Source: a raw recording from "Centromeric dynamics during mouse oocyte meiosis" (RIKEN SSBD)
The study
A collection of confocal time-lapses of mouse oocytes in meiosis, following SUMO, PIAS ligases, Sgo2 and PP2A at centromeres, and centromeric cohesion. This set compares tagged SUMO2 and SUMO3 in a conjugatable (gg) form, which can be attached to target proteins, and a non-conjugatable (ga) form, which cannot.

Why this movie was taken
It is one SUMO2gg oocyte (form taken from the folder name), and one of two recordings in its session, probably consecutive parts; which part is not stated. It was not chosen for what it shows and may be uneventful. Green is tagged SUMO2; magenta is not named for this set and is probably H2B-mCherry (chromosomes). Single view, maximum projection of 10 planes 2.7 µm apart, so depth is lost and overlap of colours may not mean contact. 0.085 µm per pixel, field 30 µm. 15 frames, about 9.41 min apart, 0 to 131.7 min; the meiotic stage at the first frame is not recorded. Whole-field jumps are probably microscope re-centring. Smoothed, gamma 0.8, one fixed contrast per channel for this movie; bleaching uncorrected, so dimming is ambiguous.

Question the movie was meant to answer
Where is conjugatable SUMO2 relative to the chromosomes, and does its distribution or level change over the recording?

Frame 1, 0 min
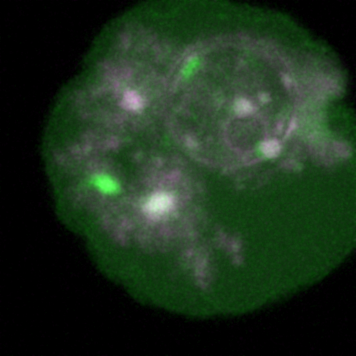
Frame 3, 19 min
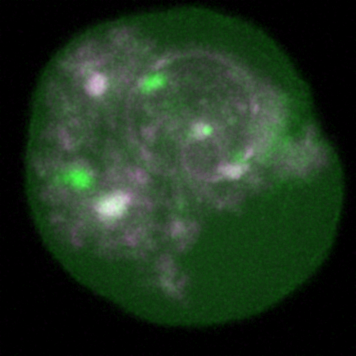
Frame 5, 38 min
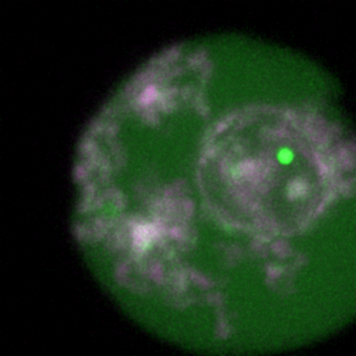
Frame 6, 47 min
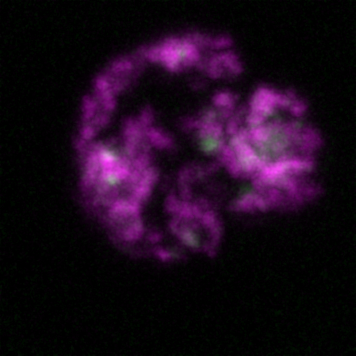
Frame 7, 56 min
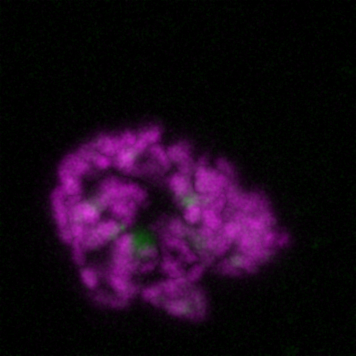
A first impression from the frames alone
SUMO2 bodies turn over just before envelope breakdown: two fade while one round focus grows. Seen: the compact focus enlarges from about 0.9 to 1.4 µm and brightens by 38 min. The nucleolar-rim body thins to a crescent at 28 min and is gone at 38 min. The envelope-side body is bright at 28 min and only a faint patch at 38 min. Breakdown follows before 47 min. Established: SUMO conjugation and removal are reversible, and endogenous PML bodies are reported absent in mouse oocytes. Inference: material may pass through the nucleoplasm from older bodies to the focus, as in condensate coarsening, or a kinase-driven switch may change what scaffolds SUMO2 before breakdown. Rotation relative to 2.7 µm-spaced planes could mimic part of this.

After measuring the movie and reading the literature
SUMO bodies fade just before nuclear breakdown
In two of two mouse egg cells filmed up to the opening of the nucleus, SUMO-containing bodies away from chromatin faded in the last image before it opened, while one small round SUMO spot in one of the cells kept growing; whether the two are linked is not shown.

What this rests on must come first: two oocytes, maximum projections of planes 2.7 um apart, no marker for the bodies, no arrested or non-conjugatable control at this stage. Cause and identity are therefore untested.

A fully grown mouse oocyte enters meiosis by dismantling its nucleus. This movie catches the last 38 minutes before that, with tagged conjugatable SUMO2. Besides chromocentres, the nucleus holds two elongated, chromatin-poor SUMO2 bodies and, from 9 min, a small round focus.

The observation holds in this oocyte. The focus gains 6-9 fold in signal between 9 and 38 min in fits that allow for clipping; its widening is model-dependent. The envelope body falls 86% between 28 and 38 min and the rim body can no longer be told from chromatin. Chromocentres dim in the same step, by 34-60% in green, with red falling too, so depth or chromatin change explains part of the loss, perhaps much of the rim body's.

The second oocyte, with SUMO3, is the only other movie of the five opened that starts before breakdown. All four chromatin-poor bodies measured weaken in its last frame before breakdown, by at least 63, 52, 32 and 58%, while two chromocentres hold. They are reduced rather than abolished; earlier values that suggested complete loss sampled wrong positions. The fade is thus seen in two of two oocytes. The nucleoplasm brightens in both, as dispersal would give, but in the second the nuclear outline also shrinks, which could concentrate it.

The second oocyte also has a small chromatin-poor body near the nucleolus that grows about 2.5 fold over four frames, then is lost with the rest. Growth of a small body may therefore be common, but the particular exchange, two fading while one keeps growing, was seen in one of two oocytes. Timing also speaks against transfer: the focus roughly triples before the envelope body shows any net loss. Projection could still have produced part of the fade and cannot be excluded as a contributor; it is a poor explanation for a focus that grows through four successive frames.

The likeliest reading, by inference, is partial dispersal of nuclear bodies at M-phase entry, with the focus a separate condensate or aggregate. Speckle identity is plausible from shape and position, and SUMO can enter enlarged speckles after proteasome inhibition. PML bodies are reported absent, and oocyte droplets are known to coarsen during growth. I found no report of SUMO bodies filmed fading before breakdown, but the source paper was not available. Dissolution of nuclear bodies at division entry is a familiar kind of event, so what remains new is modest. Fine z-stacks with a speckle marker in several oocytes, with and without CDK1 inhibition, would settle it.

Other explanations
1. Rotation, depth or projection alone (0.25). For: L22 chromocentres dim 34-60% at 38 min in green, and body signals vary by tens of percent earlier. Against: the envelope body falls 86%; in L16 two chromocentres hold while bodies fade; same timing in 2 of 2.
2. Transfer or coarsening from the bodies into the focus (0.07). For: opposite changes at 28-38 min, loss about 400-550, gain about 170-330. Against: the focus triples at 9-28 min with no net loss of the envelope body; in L16 the growing body is lost together with the others; nucleoplasm could supply or absorb more than either amount, though that budget is rough because a maximum projection is not a volume sum.
3. Kinase- or protease-driven switch (0.6 as general cause of the fade, untested). For: timing in 2 of 2. Against: nothing measured, but no perturbation.
4. Focus as tagged-protein aggregate, or a Cajal-like or other nuclear body (undecided). A smaller growing chromatin-poor body in L16 argues against a one-off speck, but it did not persist.
5. Clipping as source of growth: rejected for signal, partly true for diameter.

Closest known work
Nearest, opened: PMC9194678 (opening and keyword passages). Same: mouse oocyte, SUMO at nucleolus and pericentromeric heterochromatin, endogenous PML bodies absent, SUMO in enlarged SC35 speckles after proteasome inhibition. Differs: the passages I read show no live dissolution or growing focus before breakdown. Left as new: only the timing of the fade in two live oocytes, and one growing focus.
PMC9424315 (keyword passages): speckle, Coilin and other droplets coarsen in growing mouse oocytes; no SUMO hit, not the minutes before breakdown.
PMC11982682 (keyword passages): SC35 bodies in surrounded-nucleolus oocytes are large, few, rounded, near the chromatin ring, low in chromatin; no SUMO or live timing.
PMC4616058 (keyword passages): SENP3, a SUMO-2/3 protease, is nuclear and needed for timely breakdown; no such bodies in the passages read.
PMC9616507 (keyword passages): nuclear poly(A) domains; no SUMO hit.
PMC8823707 (abstract only): early-prophase release of ribonucleoproteins from chromatin in chicken cells.

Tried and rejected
Threshold sizing and direct FWHM were inflated by clipping and replaced by censored fits. Focus aperture sums in frames 2-3 (114, 152) include a chromocentre. L16 frame-5 positions guessed by eye were wrong and are replaced by registered upper limits. My earlier finding of no growing body in L16 was wrong; a check shows one. Registration in L22 failed its own check, missing the focus by about 4.5 um. The focus could not be followed through breakdown: spots in frame 6 and the green dot later cannot be linked to it. L19, SUMO3ga L11 were not opened (limit of five).

